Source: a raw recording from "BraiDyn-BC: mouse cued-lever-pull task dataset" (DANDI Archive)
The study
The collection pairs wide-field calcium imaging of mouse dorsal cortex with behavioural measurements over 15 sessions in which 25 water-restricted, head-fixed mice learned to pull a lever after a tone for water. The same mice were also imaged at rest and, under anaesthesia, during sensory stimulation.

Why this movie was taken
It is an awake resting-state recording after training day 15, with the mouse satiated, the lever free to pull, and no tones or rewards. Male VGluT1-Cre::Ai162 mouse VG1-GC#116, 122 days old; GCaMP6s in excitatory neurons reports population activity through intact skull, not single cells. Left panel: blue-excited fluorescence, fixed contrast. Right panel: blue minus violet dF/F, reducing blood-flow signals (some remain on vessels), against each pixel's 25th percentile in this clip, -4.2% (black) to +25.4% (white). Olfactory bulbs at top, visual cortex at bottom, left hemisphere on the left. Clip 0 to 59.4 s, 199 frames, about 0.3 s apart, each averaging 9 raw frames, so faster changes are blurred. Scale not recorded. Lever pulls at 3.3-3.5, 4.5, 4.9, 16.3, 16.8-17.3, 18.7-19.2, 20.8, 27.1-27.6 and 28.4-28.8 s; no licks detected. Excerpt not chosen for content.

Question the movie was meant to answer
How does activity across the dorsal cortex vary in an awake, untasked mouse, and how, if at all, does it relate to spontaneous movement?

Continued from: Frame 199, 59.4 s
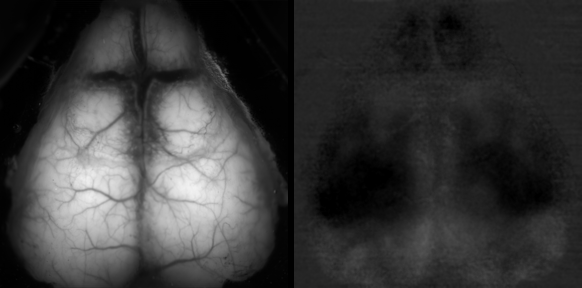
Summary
The dorsal cortex of this awake, satiated mouse never rests in one state. Its excitatory populations, coupled through thalamus, callosum and long-range connections and biased by arousal, trade activity within one to several seconds. GCaMP6s reports pooled calcium and lags fast changes. From a patchy start (0 s), activity spread broadly before the first pull (3.3 s), then passed through somatosensory and parietal cortex before collapsing by 6.3 s. Visual cortex flashed on both sides at 12.3 s, then gave way to somatosensory cortex by 13.5 s. Strong bilateral sensory surges accompanied pulls at 16.3-17.3 s and 27.1-28.8 s; frontal motor troughs followed. A surge about half as large came at 36.3-36.6 s without a logged pull. Frontolateral motor and anterolateral sensory cortex dominated at 40.5 s and returned at 45.0-46.8 s. A brief widespread rise at 57.9 s ended in a somatosensory trough by 59.4 s. Most patterns were bilateral, but visual cortex was often lopsided.

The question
How activity varies is fairly clear: large, mostly mirrored patterns replace one another, as in the somatosensory-visual contrast at 13.5 s and its reverse at 9.6 s. The link to movement depends on which movement is counted. Lever pulls are a poor guide: sensory cortex surged at 16.5-17.1 and 27.3-28.8 s, but not at 18.7 or 20.8 s, and surged weakly at 36.3 s without a pull. Body movement is a better guide. In 2 s averages, body load tracks somatosensory activity closely (correlation 0.90, against at most 0.40 when the two are shifted in time), including the modest movement over 36-38 s, and two other resting mice show the same (0.88 and 0.78). This rests on few bouts and cannot show which came first. The rest is not explained by body load: the frontolateral episodes at 40.5 and 45.9 s and the visual flashes came while the body was nearly still. Whisking, face movement and pupil size were unavailable here, so movement-free activity cannot be established. Uncorrected fluorescence shows the same surges, so blood correction does not create them.

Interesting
1. Sensory surges often gave way to parietal-visual bands and a frontal trough moving backward (17.1-20.1, 28.5-30.3 s; shorter at 36.6-37.5 s). The frontal dip is equally present in uncorrected fluorescence, but half or more of the spread into lateral somatosensory cortex after the big bouts comes from blood correction. This may be an arousal-linked sequence that movement engages. Confidence is moderate for the order, low for the backward spread and the cause. Test it across sessions with pupil and face video, and record spikes to separate lost firing from correction error.

2. Left and right visual cortex separated repeatedly (3.0, 15.6, 32.1, 45.6, 54.3-55.5 s) while other areas stayed mirrored: their correlation across the clip is 0.68, against 0.93 or more for paired frontal and somatosensory areas. Eye-specific input or local dynamics could explain this. Confidence is high for the asymmetry, low for its source. Compare darkness with one-eye stimulation while tracking both eyes.

3. The sagittal sinus flashed near three bout onsets and at 36.3 s, each time within a window of raised body load and often with brighter olfactory bulbs. No clear in-plane brain shift came with these flashes, whereas small shifts did come with the frontolateral episodes. A brief drop in venous blood at movement onset is therefore likelier than sideways motion for the flashes, and orofacial movement is plausible for the frontolateral state. Confidence is moderate for the coincidences, low for sniffing and chewing. Record respiration and face video, examine the violet channel and image GFP-only controls.

